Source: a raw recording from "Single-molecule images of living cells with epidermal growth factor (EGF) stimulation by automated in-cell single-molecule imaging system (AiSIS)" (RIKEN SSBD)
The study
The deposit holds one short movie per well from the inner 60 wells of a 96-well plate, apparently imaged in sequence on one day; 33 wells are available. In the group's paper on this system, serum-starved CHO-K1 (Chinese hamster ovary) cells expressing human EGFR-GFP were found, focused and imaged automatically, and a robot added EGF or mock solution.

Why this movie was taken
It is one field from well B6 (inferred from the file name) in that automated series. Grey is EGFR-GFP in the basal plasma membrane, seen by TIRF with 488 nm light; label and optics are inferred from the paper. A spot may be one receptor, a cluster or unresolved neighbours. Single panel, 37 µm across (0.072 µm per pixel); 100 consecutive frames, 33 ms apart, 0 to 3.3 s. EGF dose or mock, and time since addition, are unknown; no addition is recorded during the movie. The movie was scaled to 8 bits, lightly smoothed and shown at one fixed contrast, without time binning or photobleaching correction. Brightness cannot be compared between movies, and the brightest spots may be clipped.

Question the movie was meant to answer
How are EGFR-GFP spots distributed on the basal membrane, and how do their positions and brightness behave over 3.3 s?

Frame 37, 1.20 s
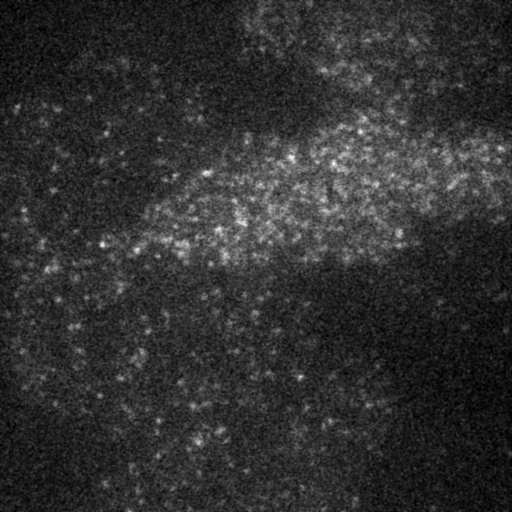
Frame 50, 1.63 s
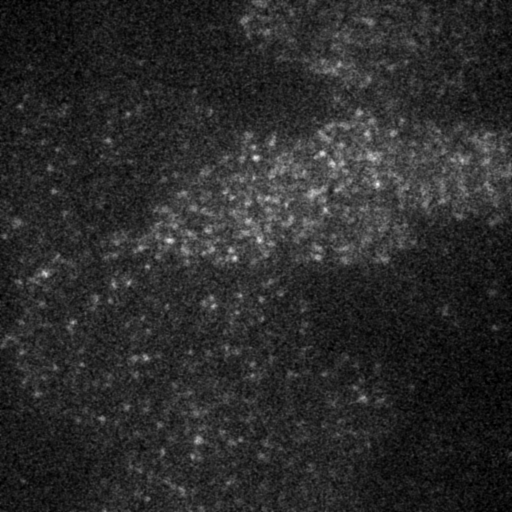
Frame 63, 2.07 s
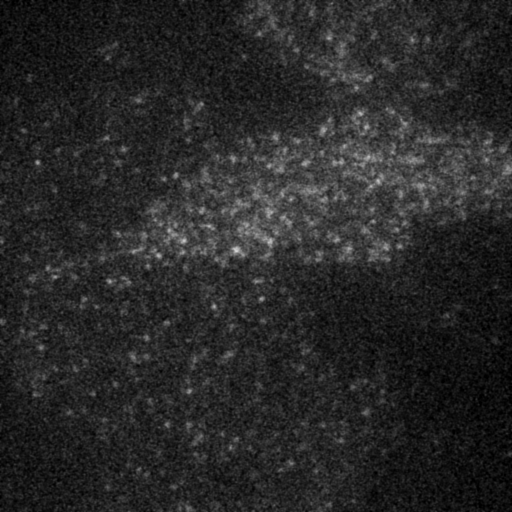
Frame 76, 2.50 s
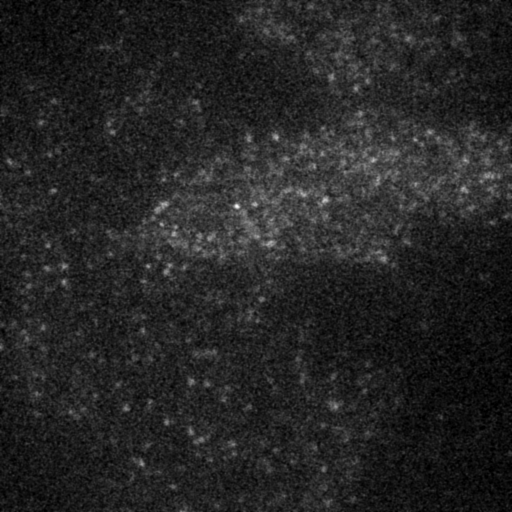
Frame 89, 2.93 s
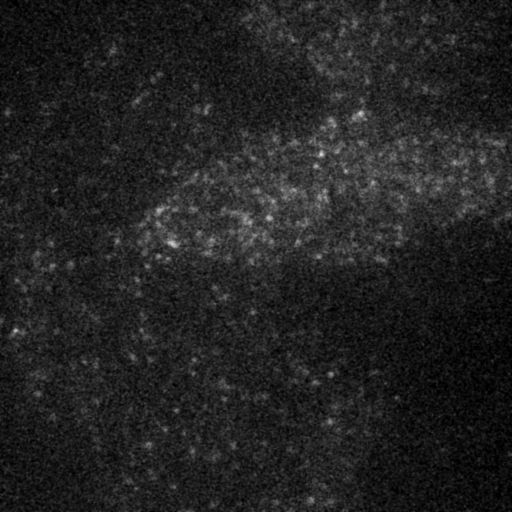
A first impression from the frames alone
The dark slit lines up with a sharp, straight step in receptor signal. The slit is clear at 1.03-1.63 s. At about 2.63-3.10 s the same line looks like the upper end of a nearly straight boundary, roughly 2-3 µm long, with more signal on the narrow-end side and less on the other. A receptor-rich streak runs along it at 2.73-2.80 s. Diffusion at about 0.1 µm²/s would blur a free step by some 0.3-0.4 µm in 0.3 s, so a step that stays sharp needs a cause. Inference: it may be a border between two abutting or overlapping cells, a fold or height step over the glass, or a barrier to receptor exchange. If it is a cell border, the 'dense cell' is not a single cell.

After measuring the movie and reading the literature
Late receptor step beside a fixed dark slit
In one cell, a short sharp step in receptor brightness appears beside a fixed dark slit after about 1.3 s; simulations without a barrier make equally strong and sharp steps, but did not reproduce its growth from nothing or its place beside the slit, so its cause is open.

This rests on one step in one cell, and the tests that would name its cause, a membrane dye, interference imaging, FRAP and a second field, could not be run.

The dense cell has a small dark slit that stays within about 2 pixels of (330,190) throughout and is twice as deep as any other dark point in the cell interior. Whether it is poor membrane contact, debris or a shadow on the camera side is unknown.

Beside it, late in the movie, lies a vertical step in EGFR-GFP signal. It runs about 2 µm and fades below row 220; its edge is at 328.5±0.4 px with sigma 1.2±0.5 px. It is not an effect of averaging, since single frames show it, nor of camera columns or compression. Two slow spots form most of the streak, but a weaker step, 53 against 33, remains without three spots.

The step is not there at first. The sides are equal for about 1.3 s (R/L 0.94-1.12), and the ratio then falls to 0.46-0.54. That speaks against a static border between cells, a fold or a fixed height step. 

Sharpness does not call for a barrier. In simulations without one, the strongest step is as sharp in 52-70% of runs, because few emitters remain. Strength is harder. Receptors spread evenly and matched to the movie's graininess never reach it, 0 of 69. The movie has more micrometre-scale unevenness than that everywhere in the cell, early and late. With unevenness tuned to match, the strength is reached in 6 of 66 runs; with less, in 3 of 66 and 0 of 70. So strength alone is within reach of chance in an uneven cell.

Two things speak against chance. None of those 202 runs produced such a step where the place had been nearly flat at the start, and no simulation placed one at this site. The pairing with the slit was, however, noticed after the fact.

For a barrier the evidence is also thin. Spots cross at 9 of 190 against 9.6% elsewhere, but 11.9% of comparison lines are as low, and the rate was alike before the step existed, 10 of 168. The method does see the cell's lower edge, 1 of 213. A leaky barrier stays possible. Local lifting of the membrane on the right would explain its faster loss, not the signal kept on the left.

The nearest paper opened, PMC6650801, reports slow EGFR-eGFP pools in CHO cells; the system's own paper reports cell-averaged mobility. Neither, in the passages read, describes such a step.

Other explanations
(1) Leaky barrier or cytoskeletal/adhesion structure with the slit as its visible end, 0.2. FOR: position, persistence, growth not reproduced by the null; crossings at the line are on the low side, 9 of 190 (4.7%) against 9.6% pooled elsewhere for x=327-329, frames 46-99. AGAINST: 11.9% of comparison lines are as low, so it is not distinguishable; frames 1-45 are similar, 10 of 168 against 9.8%, before any step existed. These counts overlap between lines. The crossing count can see a real limit: 1/213 and 0/133 at the visible lower cell edge, y=262-263.
(2) Membrane on the right lifting from the glass, 0.15. FOR: growth; R falls to 0.28 of start against 0.37-0.44 in three other regions. AGAINST: L keeps more (0.54). Needs a dye or interference image; not runnable.
(3) Static cell-cell border, overlap, fold or fixed height step, 0.05. AGAINST: R/L 1.12 at the start; the step ends after 2 µm inside a continuous cell.
(4) Camera column, compression, splice or averaging, 0.02. AGAINST: checks.
(5) Something else, 0.08.
The slit itself may be dust or a camera-side shadow, debris, or poor membrane contact; one field cannot separate these.

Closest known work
Nearest opened: PMC6650801 (passages): EGFR-eGFP in CHO, D 0.11 falling to 0.07 µm²/s, immobile fraction 0.14-0.15; same receptor and mobility, slow pools expected, no sharp micrometre-scale boundary in the passages read. PMC6076334 (passages): same system; cell-averaged slowing and sub-micrometre confinement. PMC11217499 (passages): topography makes randomly spread proteins look clustered and leaves localisation-free zones under TIRF; same caution, but super-resolution with a dye and no growing straight step. PMC10170156 (passages): EGFR in tetraspanin nanodomains; far smaller scale. PMC5057110 and PMC3046177 (abstracts only): short-lived protein cages; micrometric lipid domains. Left as new: only one straight step that grows within seconds beside a fixed dark slit.

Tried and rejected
My first draft leaned on a 4,000-emitter null; a check shows it is about twice as grainy as the movie (0.090-0.096 against 0.051 early), so it was replaced by the uneven-membrane null of a check, whose unevenness (10, 13, 16%) was tuned to the movie. The nulls of checks had the cell-wide maximum contaminated by the cell edge. The 5,000-emitter null gave 3% and the 8,000 one 0%. My first crossing sum (11 of 131 for x=328-331) showed no deficit; x=327 alone was low (0 of 36 and 2 of 76 in all for frames 51-99), so the test was redone against about 160-290 comparison lines. Displacements near the line show no hindrance but rest on 42 and 7 links. A connected-area measure of the void failed. Eight searches found no micrometre-scale receptor step.

